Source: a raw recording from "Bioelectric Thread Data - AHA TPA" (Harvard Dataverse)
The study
Fibrin threads seeded with human iPSC-derived cardiomyocytes (WTC-GCaMP6f) and 5% cardiac fibroblasts are meant to carry excitation between pieces of heart tissue. The collection was made to measure their electrical and calcium behaviour under different fabrication conditions.

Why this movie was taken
It is one of repeated, non-independent trials on one thread, unpaced or paced at 0.5-2 Hz; here 1.9 Hz. RPMI/B27 culture is inferred from file names. Pacing site is logged as "top right". The trigger records 16 pulses, first at 0.28 s, then every 0.526 s; a pulse does not imply a response. Four panels show one field. Top: voltage-dye camera (di-4-ANEPPS), raw left, -dF/F (0-2%) right, dominated by motion and vibration and not a reliable voltage readout. Bottom: GCaMP6f, raw left, dF/F (0-21.6%) right, brighter for higher calcium. Channel identities are inferred. 409 frames of 20 ms, each averaged from 1 ms frames, cover 0-8.18 s; 60 µm per camera pixel, enlarged 2x. Change is against a running baseline (2 s top, 4 s bottom), lightly smoothed. Motion is uncorrected, glow beside tissue may be scattered light, and contraction-blocker use is unrecorded.

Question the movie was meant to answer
Does calcium in the thread change during 1.9 Hz pacing, and if so when, where and how does it relate to the pulses?

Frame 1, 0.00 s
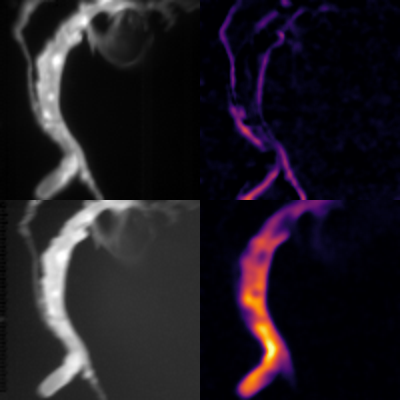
The cardiomyocytes in this fibrin thread form a miniature strand of heart muscle, with a small fraction of fibroblasts that probably help remodel and bind the matrix. In such tissue, a depolarised myocyte passes current to its neighbours through gap junctions. Each action potential opens L-type calcium channels, and the entering calcium releases more from the sarcoplasmic reticulum, driving contraction until pumps and exchangers clear it. GCaMP6f follows that calcium with some lag. Pacing at 1.9 Hz leaves 526 ms per cycle, testing whether the cells can fire, release and recover in time.

The thread already holds raised calcium 0.28 s before the first recorded pulse, so that pulse cannot be the cause. Spontaneous firing or unrecorded earlier stimulation could explain it. The signal is strongest at the lower bend, continues into the short end piece and weakens toward the upper end, nearer the logged pacing site. One frame cannot tell whether that gradient reflects conduction, staggered recovery or uneven cell density. Two weak spots coincide with bright raw fluorescence, probably steady signal diluting the fractional change. The slender side strand shows little calcium signal and may hold few myocytes. Edge-bound signal in the voltage panel suggests movement, not a readable action potential.

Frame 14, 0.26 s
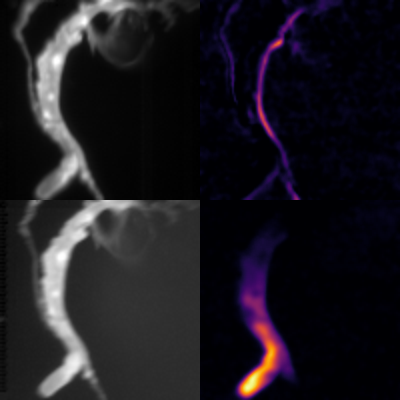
The thread is finishing a calcium transient in sequence: the upper myocytes recover first while those in the short end piece are still loading. GCaMP6f signal falls steadily from the upper end to near baseline, and the lower bend brightens slightly, then begins to fade. The end piece keeps rising until about 0.2 s and is now the brightest region. Because one end rises as the other falls, uneven cell density alone cannot explain the earlier gradient. An excitation wave travelling from the upper end toward the end piece fits best, although locally slower calcium release or removal could contribute. The upper decline probably reflects SERCA returning calcium to the sarcoplasmic reticulum and the sodium-calcium exchanger extruding it.

All of this precedes the first recorded pulse at 0.28 s, so the end piece will probably still be high in calcium when it arrives. The voltage panel's signal switches from the thread's outer edge to its inner edge, which indicates sideways movement, perhaps from contraction and relaxation.

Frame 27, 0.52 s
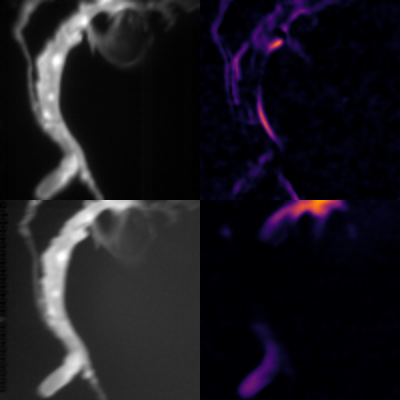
The upper tissue, nearest the logged pacing site, starts a new calcium transient while the end piece is still clearing the last one. GCaMP6f signal appears there faintly at 0.34 s, about 60 ms after the 0.28 s pulse, and is clear by 0.40 s. That order fits capture by the stimulus, although one response could still be a coincidental spontaneous beat.

The rise then advances into the upper thread, covering about 0.9 mm between 0.44 and 0.52 s, or roughly 1.1 cm/s on the stated scale of 60 µm per camera pixel (about double if the view spans the logged 12 mm field). Either speed is slow: calcium waves of 10 cm/s or more are reported in other tissue made from human iPSC-derived cardiomyocytes [PMC13349655]. Sparse gap-junction coupling or incompletely recovered sodium channels could explain it, though a calcium front only approximates the electrical one. Its direction strengthens the earlier reading of a wave running from the upper end toward the end piece.

Ahead of it, the middle thread has returned to baseline, and the end piece has lost most of its signal, probably through continued SERCA uptake and sodium-calcium exchange. Slow travel may therefore give the far end time to recover.

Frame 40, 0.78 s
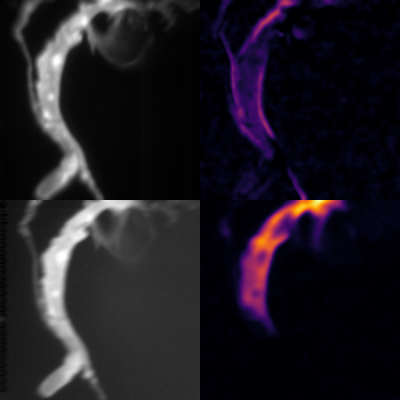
The tissue is passing a single excitation wave down the thread, and each newly reached stretch is loading calcium. The GCaMP6f front covers roughly 2.7 mm in 0.26 s, about 1.1 cm/s, and stops just short of the lower bend without having stalled. That steady advance supports conduction through coupled myocytes. The end piece clears to near baseline by about 0.70 s, before the front arrives, so slow travel does give it time to recover.

The upper tissue loads slowly and is still near its maximum at 0.78 s, about 25 ms before the next pulse at 0.81 s. At 0.26 s the same cells were nearly recovered before a pulse, so they are not repeating identically at 1.9 Hz. If their membranes are still refractory, the next pulse will probably fail, though high calcium alone does not prove that.

The voltage panel gains a faint signal across the thread's body, extending slightly beyond the calcium front. It could include depolarisation, but contraction could also produce it.

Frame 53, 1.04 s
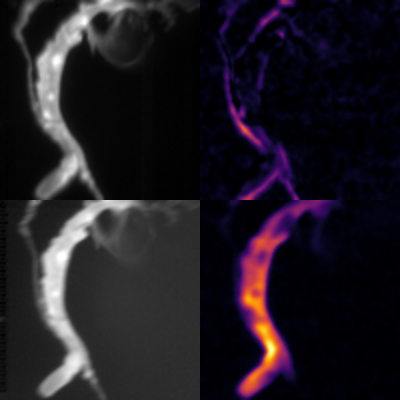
The wave completes its passage into the short end piece, while the upper tissue relaxes without answering the 0.81 s pulse. GCaMP6f signal was just short of the lower bend at 0.78 s; its front enters the end piece by 0.92 s and nears its tip by 0.96 s, holding roughly 1.2 cm/s through the bend. The bend and end piece then load strongly.

Upper calcium should have risen by about 0.87-0.93 s if the second pulse had captured as the first seemed to, but it falls steadily through 1.04 s. The simplest explanation is that those myocytes were still refractory, their action potentials probably outlasting the interval. A small beat hidden within the decay cannot be excluded.

Calcium is now distributed much as at 0.00 s, about two pacing intervals ago. This suggests 2:1 capture, though spontaneous beating near 1 Hz would look similar. The 1.33 s pulse will help test this. The voltage signal again follows edges, as motion would.

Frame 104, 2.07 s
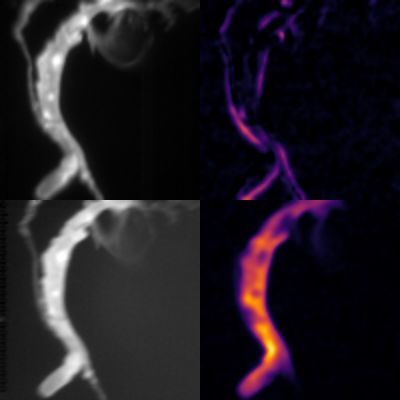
The thread is answering every other pulse: the 1.33 s stimulus is followed by a new wave, the 1.86 s one apparently by none. The upper cells have recovered by the third pulse and show no clear rise at 1.38 s, but are strongly loaded by 1.56 s. The fourth pulse finds them still high in calcium, and their GCaMP6f signal falls afterward. Persistent refractoriness remains the likeliest cause, although block nearer the electrode, outside the field, could also drop alternate beats.

The new front again runs about 1.1 cm/s toward the end piece, which is almost clear by 1.72 s and reloading at 2.07 s, so the repeat strengthens the case for coupled conduction. Two pulse intervals make 1.05 s, placing this moment about 20 ms earlier in the cycle than 1.04 s; the slightly less loaded end piece agrees. This favours 2:1 capture, though a spontaneous rhythm of nearly the same period is not yet excluded.

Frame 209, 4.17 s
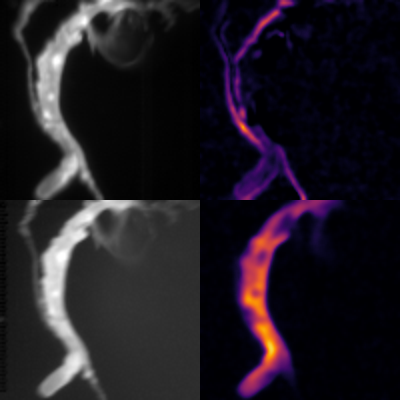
The thread has settled into a stable rhythm: one wave for every two pulses, with the same path and strength. Calcium at 4.17 s matches 2.07 s almost exactly, four pulse intervals earlier. The 2.38 s pulse is answered and the 2.91 s one is not. After the 3.44 s pulse, GCaMP6f signal appears in the upper tissue by 3.53 s and again advances at about 1.1 cm/s, while the end piece has mostly cleared by 3.77 s. The 3.96 s pulse finds the upper cells loaded, and their calcium falls afterward. Unchanged amplitude suggests that each responding beat recovers enough channels and refills the sarcoplasmic reticulum.

This near-exact locking strengthens 2:1 capture. However, the wave already present at 0.00 s had nearly the same phase, implying unrecorded earlier pulses or a spontaneous rhythm that happens to match.

The faint body-wide voltage signal also travels down the thread, slightly ahead of calcium. Depolarisation probably contributes, although tissue pulled by contracting neighbours could move early too.

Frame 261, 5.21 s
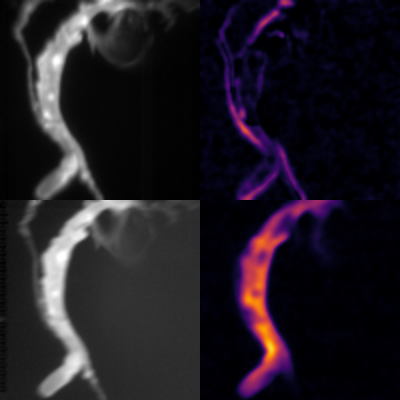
The thread repeats the same 2:1 cycle: the cells answer the 4.49 s pulse with one conducted wave and show no separate response to the 5.02 s pulse. The upper myocytes are near baseline at 4.51 s and loaded by 4.69 s. Their calcium front then covers about 1.8 mm between 4.87 and 5.03 s, still near 1.1 cm/s, and the end piece is about half loaded at 5.21 s.

The upper cells' calcium transient, followed from its start near 3.53 s to near baseline around 4.35 s, lasts roughly 0.8 s. That exceeds one 526 ms interval but fits within two, consistent with refractory cells skipping alternate pulses. It does not prove it: calcium usually outlasts the action potential, and in other cardiomyocytes made from human iPSCs both shorten at faster rates [PMC9830584].

GCaMP6f amplitude and pattern match 4.17 s, so there is no visible sign of fatigue or calcium overload. The voltage signal repeats less faithfully, with less body-wide signal in the end piece, so its link to depolarisation remains uncertain.

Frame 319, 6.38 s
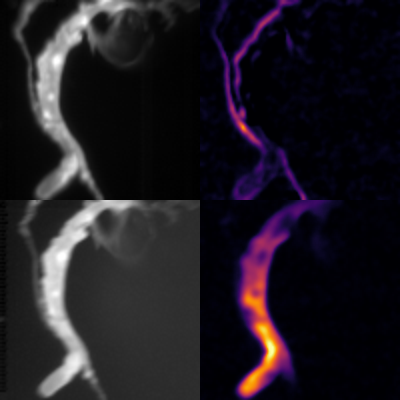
The thread completes another 2:1 cycle: the 5.54 s pulse is followed by one conducted calcium wave, and the 6.07 s pulse by no separate response. The upper cells are near baseline at 5.59 s and loaded by 5.79 s. Their GCaMP6f signal is strongest near 5.99 s, then falls through 6.38 s, so the later pulse probably met cells too recently activated to fire again.

At 5.79 s the thread holds two beats at once, a new wave in the upper tissue and residual calcium in the end piece, with recovered muscle between them. The front then runs about 2 mm in 0.2 s, still near 1.1 cm/s. The end piece has cleared by 5.99 s, before the front arrives, and is strongly loaded again by 6.38 s.

The end piece and bend look fuller than at 5.21 s because this moment falls about 120 ms later in the cycle; a stronger beat is not needed to explain it. The end piece's faint body-wide voltage signal could be depolarisation or contraction.

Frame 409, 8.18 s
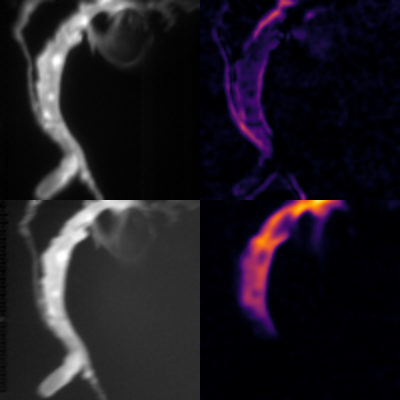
The thread keeps conducting one wave for every two pulses through to the end of the recording, answering the 6.59 and 7.65 s pulses but not the 7.12 s one. After that dropped pulse, the upper cells' GCaMP6f signal falls to near baseline by 7.66 s while the bend and end piece load and then fade. After the 7.65 s pulse, upper calcium rises visibly by 7.78 s. The front then travels about 2.7 mm between 7.92 and 8.18 s, again near 1.1 cm/s, through recovered muscle. The end piece is almost clear by 8.06 s, probably through SERCA uptake and sodium-calcium exchange.

Calcium at 8.18 s nearly matches 7.14 s, so the locking shows no visible drift. Together, the cycles best fit 2:1 capture of coupled myocytes, with refractoriness the likeliest limit. A matching spontaneous rhythm is now implausible: in companion recordings this thread follows every pulse at 1 and 1.7 Hz, and unpaced it fires only once in about 8 s. The last pulse, at 8.17 s, comes too late to judge. The body-wide voltage signal again leads calcium, but contraction still confounds it.

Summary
Cardiomyocytes in this fibrin thread conduct like a very slow strip of heart muscle. Excitation probably spreads through gap junctions, and each activated cell loads calcium, which GCaMP6f reports, before clearing it. A wave already under way at 0.00 s empties from the upper end first. After the 0.28 s pulse, upper cells brighten faintly by 0.34 s; the new front reaches the end piece by 0.92 s and nears its tip by 0.96 s, travelling at roughly 1.1 cm/s on the stated scale of 60 µm per camera pixel (about double if the view spans the logged 12 mm field). The 0.81 s pulse finds upper cells still loaded, and their calcium falls without a separate response. This cycle repeats every 1.05 s, two pacing intervals, with little change in timing or strength through 8.18 s. Refractoriness probably drops alternate beats, though action potential duration was not measured. The nearly unchanging amplitude suggests that each responding beat refills its calcium stores adequately.

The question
Calcium clearly changes during pacing, from the upper thread through the bend into the end piece. A wave follows every odd-numbered pulse (0.28, 1.33, 2.38, 3.44, 4.49, 5.54, 6.59, 7.65 s), starting in the upper tissue about 65 ms later each time. The seven intervening pulses from 0.81 to 7.12 s produce no separate rise; the 8.17 s pulse is too late to judge. The 0.52 s frame shows the start, 2.07 and 5.21 s the thread with calcium raised along its whole length, and 8.18 s the last wave in transit. Stable 2:1 capture is the best answer. This movie alone leaves a matching spontaneous rhythm possible, because a wave is present at 0.00 s, but companion recordings make it implausible. The thread follows every pulse at 1 and 1.7 Hz, and each of two unpaced recordings shows only one beat in about 8 s, starting in mid-thread. The wave at 0.00 s therefore probably reflects pacing that began before the recording. The voltage panel cannot settle why alternate pulses fail.

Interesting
1. Conduction takes longer than one pacing interval: calcium needs about 0.6 s to travel from the upper end to the tip. The lower bend therefore rises near the dropped pulse and could mislead a local recording. I am confident of the delay, less so of its cause. Companion trials take 0.58 s at 1 Hz but 0.80 s at 1.7 Hz, so incomplete recovery slows fast beats but explains little here, where cells beat only every 1.05 s. Weak coupling or immature sodium current remain. Test with connexin-43 staining and upstroke measurements.

2. The limit for following every pulse is sharp: the thread follows 588 ms intervals but not 526 ms. Calcium duration itself does not set it, since transients lasting about 0.8 s here shorten to about 0.5 s at 1.7 Hz, with roughly half the amplitude. Recovery runs down the thread at least as fast as activation; the upper end's half-width is 0.53 s and the end piece's 0.48 s. Confidence is high for the limit, low for whether tissue refractoriness or capture at the electrode sets it, and low for the small difference in duration. Test with graded intervals and stimulus strengths, and action potential mapping under a contraction blocker.

3. The wave enters the end piece without obvious delay, whereas the slender side strand shows little calcium signal. The strand may be mostly fibrin or fibroblasts. Confidence is moderate for the difference, low for composition. Test with troponin and vimentin staining, and by pacing the strand directly.

